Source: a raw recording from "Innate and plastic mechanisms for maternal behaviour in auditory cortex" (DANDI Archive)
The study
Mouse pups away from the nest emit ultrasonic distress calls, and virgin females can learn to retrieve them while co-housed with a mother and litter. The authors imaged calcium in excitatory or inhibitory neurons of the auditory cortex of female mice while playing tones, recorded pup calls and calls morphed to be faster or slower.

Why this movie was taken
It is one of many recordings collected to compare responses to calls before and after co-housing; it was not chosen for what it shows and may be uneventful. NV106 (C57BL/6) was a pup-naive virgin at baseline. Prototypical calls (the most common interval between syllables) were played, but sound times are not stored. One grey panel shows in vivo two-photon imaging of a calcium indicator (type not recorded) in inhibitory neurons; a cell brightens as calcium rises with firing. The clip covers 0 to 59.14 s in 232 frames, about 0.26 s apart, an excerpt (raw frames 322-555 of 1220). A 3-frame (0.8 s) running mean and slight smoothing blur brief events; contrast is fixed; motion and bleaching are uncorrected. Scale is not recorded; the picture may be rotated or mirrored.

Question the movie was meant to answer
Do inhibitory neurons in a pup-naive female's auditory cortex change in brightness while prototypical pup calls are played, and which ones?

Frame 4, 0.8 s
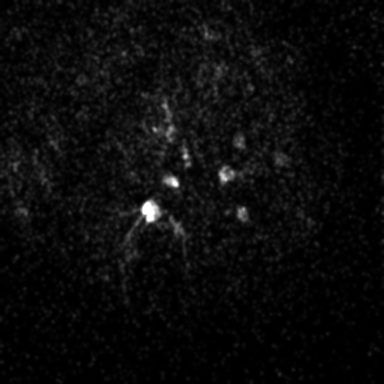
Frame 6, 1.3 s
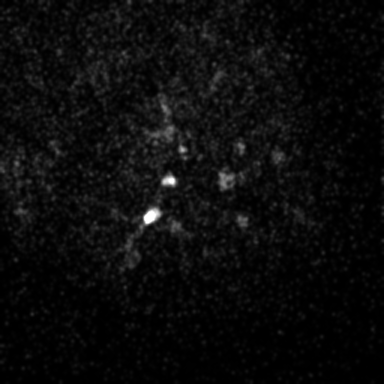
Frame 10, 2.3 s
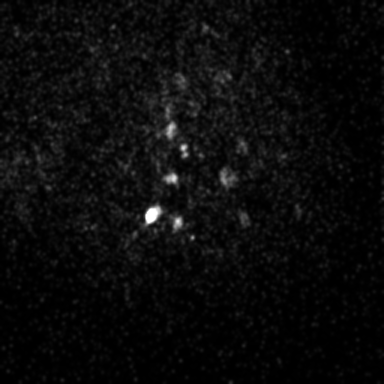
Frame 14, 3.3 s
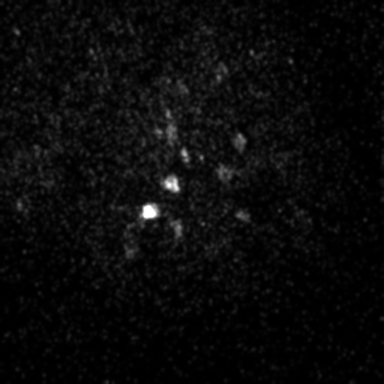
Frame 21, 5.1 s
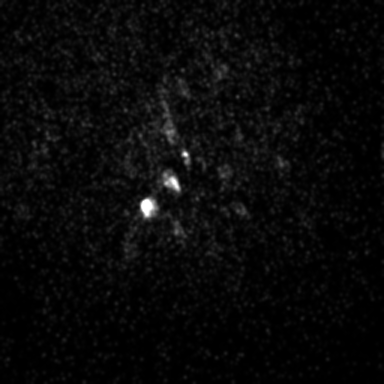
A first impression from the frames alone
Brain movement itself appears locked to the 10 s cycle. Seen: the neurite is a drawn-out rod or beaded line at 0.8 s and a spot by 1.5 s. It tends to go from elongated to a spot with a faint partner between 10.0 and 11.0, 20.2 and 21.0, 30.2 and 32.0 (weakest), 40.5 and 42.2, and 50.7 and 51.5 s. The neighbour opens into a wide soma at 10.0 and 40.7 s, just before two rises. The anatomy at 11.0, 21.0 and 32.3 s is alike. The notes report these changes singly. Together they suggest the tissue is brought to a similar depth around each presumed call. Established: sounds can evoke small body movements that predict sound-evoked cortical activity (PMC9905016, cited in the notes). Inference: the mouse may react bodily to each call, which matters both as biology and as a confound for every apparent response here.

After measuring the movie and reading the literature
One neurite's shape shifts at each presumed call
In one 59 s recording, one thin nerve process went from rod to dot at 5 of 5 testable ten-second brightness rises, but sideways motion, most other depth markers and a second recording of the same field did not show the brain moving on that cycle.

Three tests speak against the wide claim, that the brain itself moves with each call. Lateral motion in this movie is not locked to the cycle (speed p=0.88, displacement p=0.63). A depth score built from the rest of the field on off-schedule frames shows no onset step (p=0.38), though its structures are faint and the test weak. The same neurite in another baseline recording of this mouse shows no step, on the clock or at that clip's own brightness rises (p=0.43 and 0.74). The decisive tests, against a sound log, body video, silent trials and a reference stack, cannot be run.

What remains is narrower and real. Brightness rises about every 10.2 s. One thin neurite goes from rod to dot at 5 of 5 testable rises. After correction for 25 possible comparison windows, p is 0.0026 on a fixed clock and 0.00005 at the steepest rises, and onset is the best of 40 phases. Unregistered frames agree, and the lower stretch dims while the field brightens, which argues against simple calcium brightening.

It is not exclusive to the clock. Eight of fourteen rod peaks lie elsewhere, rises at 5.4, 25.6 and 54.8 s carry large steps, a cycle-variance test gives p=0.24, and the onset step is the largest of its own cycle in only two of five. Other markers are poor company: the neighbour's opening and ring cell's lower lobe come almost entirely from the 10 s event, while a second process steps weakly. Views from different cycles are no more alike at matching phases, so "brought to a similar depth" is not supported.

Processing matters. A 3-frame mean can smear movement into length and blurs timing by about 0.3 s, but rods at 10.5 and 51 s occur when lateral speed is low. The single plane cannot separate depth from tilt, and a 59 s excerpt gives only five cycles. Among five other movies, one from another mouse shows displacement locked to the cycle, uncorrected for about 24 tests.

I conclude that small tissue movements recur here and probably, at 45%, coincide with the cycle; that calls cause them is untested, at 25%. Sound-evoked twitches during auditory cortex imaging are already described (PMC13326863; see also), and axial shifts imitating activity in thin structures are known. The source record is silent on this and the paper was unavailable. The practical lesson is to distrust apparent call responses in thin processes in this excerpt.

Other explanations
1. Ongoing unlocked motion that happened to align in five cycles. For: 8 of 14 rod peaks off-clock; cycle-variance p=0.24; same-field movie null. Against: corrected p=0.0026 or lower; onset is the best of 40 phases. About 30%.
2. Calcium change in the neurite, an overlapping process or the neuropil alters its shape. For: it coincides with brightness rises, and some off-schedule rises carry steps too; no other structure tracks the rod off-schedule; the upper spot tends to brighten. Against: the lower segment dims in absolute terms; r=0.02 with field brightness and 0.10 with neurite flux. About 20%.
3. Blur from the 3-frame mean or within-frame scan distortion. For: rod score correlates with lateral speed, r=0.43 overall, 0.31 off-schedule. Against: rods at 10.5 and 51 s occur at low speed. It would still mean movement. About 5%.

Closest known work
Nearest: PMC13326863 (passages opened): moderately loud tones trigger whisking with whole-body twitches in head-fixed mice, without long-term habituation, during auditory cortex imaging. Same: sound-evoked small movement as a confound in mouse auditory cortex. Differs: tones, behaviour measured directly; here calls are presumed and movement is inferred from one neurite. Left as new: only the possibility that pup calls do this in a naive virgin and shift the imaged plane, which is untested.
PMC9905016 (passages opened): sounds evoke small stereotyped movements that predict sound-evoked activity in visual cortex. Differs: area, electrodes, no optical displacement.
PMC7318612 (passages opened): axial shifts of a few micrometres during locomotion change small structures' brightness and mimic activity. Same artefact; differs in trigger and in having a reference volume.
PMC12119086 (abstract only): haemodynamic fluorescence artefacts in two-photon imaging.

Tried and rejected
Phase folding of lateral shifts (no locking, checks, except rec_15981051). Rod-related pixel map and held-out depth score (null). Cross-cycle anatomical similarity (null). Raw-frame clock (mod 40) for all movies: brightness timing differed between recordings, so one fixed call phase was not adopted; under it, onset speed was p=0.04 in rec_15981051 and not significant elsewhere. Same-field test at the clip's own rises (null). Moment-based elongation was noisy. A first registration script failed.

